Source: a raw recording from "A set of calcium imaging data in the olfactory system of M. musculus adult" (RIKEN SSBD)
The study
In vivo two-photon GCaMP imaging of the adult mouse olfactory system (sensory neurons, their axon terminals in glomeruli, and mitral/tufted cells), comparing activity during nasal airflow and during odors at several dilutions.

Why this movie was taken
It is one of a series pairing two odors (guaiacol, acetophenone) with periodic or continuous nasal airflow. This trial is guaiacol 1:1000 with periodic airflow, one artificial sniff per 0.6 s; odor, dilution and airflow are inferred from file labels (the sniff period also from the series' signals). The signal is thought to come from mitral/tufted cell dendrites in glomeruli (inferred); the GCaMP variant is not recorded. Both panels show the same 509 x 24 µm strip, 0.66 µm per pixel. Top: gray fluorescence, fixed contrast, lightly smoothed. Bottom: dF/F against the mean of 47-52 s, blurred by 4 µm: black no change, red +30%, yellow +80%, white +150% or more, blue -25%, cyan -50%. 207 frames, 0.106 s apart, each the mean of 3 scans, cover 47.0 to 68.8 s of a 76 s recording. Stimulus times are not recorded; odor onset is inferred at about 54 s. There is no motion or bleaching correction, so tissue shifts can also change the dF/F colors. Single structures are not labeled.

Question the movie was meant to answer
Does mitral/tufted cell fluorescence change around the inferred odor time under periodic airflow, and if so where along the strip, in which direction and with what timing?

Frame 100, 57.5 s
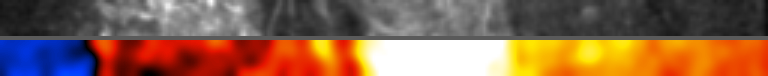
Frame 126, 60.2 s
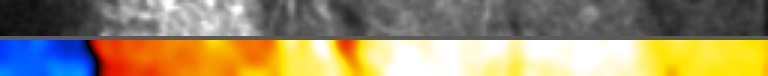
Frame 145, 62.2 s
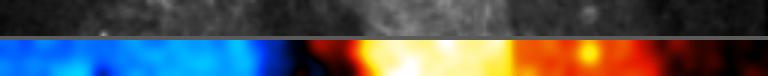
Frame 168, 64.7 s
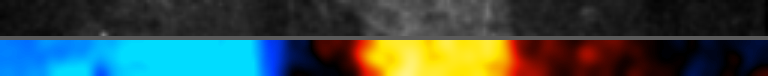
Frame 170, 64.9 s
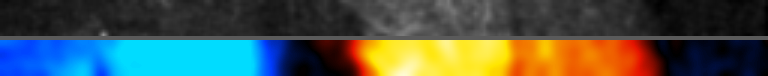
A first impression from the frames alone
Puff-timed responses overshoot after odor-period suppression and grow with each sniff. Frames: this compartment rises strongly at odor onset, returns near its mean by 56.1 s, sinks to about 30% below it with almost no puff swing, and then gives puff-timed peaks that grow from about 15-20% (66.2 s) to 40, 55, 70 and 80% (68.6 s). Its pre-odor swing was about 20%. Neither airflow nor dilution is thought to change then, so simple recovery should stop at the old swing. The notes say the overshoot recurs in a second guaiacol trial and is absent under continuous airflow. Inference: rebound from inhibition, recovery of presynaptic release (for example relief from GABA-B or dopamine control of axon terminals), or rebound currents in tuft dendrites, each seen only when a puff tests it. The movie ends before the peaks plateau.

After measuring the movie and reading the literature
Smell-silenced glomerulus returns with larger sniff-timed responses
In 2 of 2 guaiacol trials with puffed air, one input cluster of a mouse's olfactory bulb fell silent during the smell and for about five seconds after it, then answered each air puff again with responses that grew to about 2.4 times their earlier size; the cause is not known.

The cause is untested: nothing here measures odor at the nose, sensory terminals or inhibition. What is seen is as follows. 

In the far-left compartment, probably one glomerulus of mitral/tufted dendrites (inferred), each artificial sniff before odor gives a swing of 0.41±0.02 dF/F. Guaiacol excites it briefly, then silences it. It sinks to about -0.36, shows no clear step at odor end, and from about 65.5 s answers puffs again with responses that grow each sniff, to +0.81 and a swing of 0.99, 2.4 times the old one. This occurs in 2 of 2 periodic guaiacol trials and 0 of 1 with continuous flow. 

The first reader did not report a related sequence with acetophenone, in 2 of 2 periodic trials and 0 of 1 continuous. There, compartment C shows an onset transient, silence through odor end, and late growth to +1.0. C differs, however: it hardly followed puffs before odor (swing 0.05), its troughs rise too, and its late phase is about 170 degrees from its neighbor B. A third case speaks against a rule. With acetophenone, F also has a transient and then loses its excess activity, yet never overshoots (0 of 2). So 2 of 3 odor-compartment pairs do it. 

Averaging, color scale and excerpting are unlikely to have made it. Pre-odor swings scatter only from 0.39 to 0.44 despite coarse sampling, the gray panel agrees, and lateral position is stable in late frames. Puff pressure is an unlikely cause because B and F stay below their old swings. Axial focus is untested. The excerpt does hide whether the guaiacol growth levels off. 

My leading guess, about 40%, is that strong odor drive blocks the glomerulus and that responses return as odor clears. The delay, the absence of a step at odor end and C's lack of earlier air drive fit. Several measurements do not: with acetophenone, E stops at once and D stays high while C grows; E's timing does not follow A's between guaiacol trials; and A's late phase equals its air phase. The last point suits the main rival, amplified air input after relief from inhibition. 

The nearest paper I opened, PMC3578271, already shows firing above the pre-odor rate after odor inhibition, but with rapid resumption. What remains new is the delay of about 5 s and the sniff-by-sniff growth. The probable source paper could not be read and may plot these traces. All trials show the same field, probably one animal (inferred). Terminal imaging, an odor sensor and a dilution series would decide.

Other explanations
1. Air input amplified after relief from presynaptic (GABA-B/dopamine) or intraglomerular inhibition, ~28%. For: A's phase relative to B unchanged (0 to -2, -6 to 0 deg), same structures, troughs near old level. Against: no step when C and F turn off; 5 s delay; C had little air drive to amplify, and D stays active while C returns in acetophenone. Untested pharmacologically. 
2. Sensitization or overshooting recovery of sensory neurons after adaptation, ~17%. For: B loses puff locking too and recovers from about 65 s. Against: B and F do not overshoot within the movie. 
3. Post-inhibitory rebound current in tuft dendrites, ~10%. Against: build-up over about six sniffs after 5 s of silence seems slow for it (inference). 
4. Artefact (focus, bleaching, puff pressure, color scale), ~5%. Against: sharp edge, repeat, lateral alignment, no late growth in B or F beyond pre-odor. Axial focus and puff pressure were not measured directly.

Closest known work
NEAREST OPENED: PMC3578271 (passages), mouse juxtaglomerular neurons: 4 of 7 odor-inhibited neurons spike above pre-odor rate after odor; 2% of glomerular regions have OFF responses. Same: overshoot after odor suppression. Differs: firing resumes rapidly after odor, not seconds later; no puff-by-puff growth in the passages. 
PMC4219419 (passages): mitral cells occasionally show off-responses; none in nearly 1000 tufted-odor pairs. 
PMC8059884 (passages): glutamate onto mitral/tufted dendrites shows transient, prolonged, facilitating or suppressed patterns by odorant and dose; suppression nearly always accompanied by less glutamate. Differs: described mainly during odor. 
PMC4585128 (passages): responses reduced for minutes after 30 s odor; opposite sign. 
PMC3610170 (passages): apparent offset responses can come from sniff bursts. 
PMC8127944 (passages): cites excitatory rebound after inhibition in tufted cells. 
PMC3761593 ('odor afterimage'): not available; a lead only. 
LEFT AS NEW: delay of about 5 s with sniff-by-sniff growth above the pre-odor air response, in particular odor-compartment pairs.

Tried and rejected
Puff-pressure rise: unlikely, B and F stay below pre-odor swing. Lateral drift: none in A's late frames; axial focus untested. Color-scale artefact: gray panel agrees. Averaging or aliasing: each frame means 3 scans, about 5.7 frames per sniff; pre-odor swings range only 0.39-0.44, so sampling cannot make 0.99. Release from inhibition by C or F: no step in A. A quirk of A alone: C shows a related sequence. A general rule for transient-then-silent compartments: rejected, F fails 0 of 2. Clearance marked by E: timing does not track A between trials. Column map first failed on a missing file, then ran. First drift script failed, redone. A guessed id for the source paper was wrong. Absolute phases drift when the sniff period is fixed at 0.600 s, so phases relative to B are used.

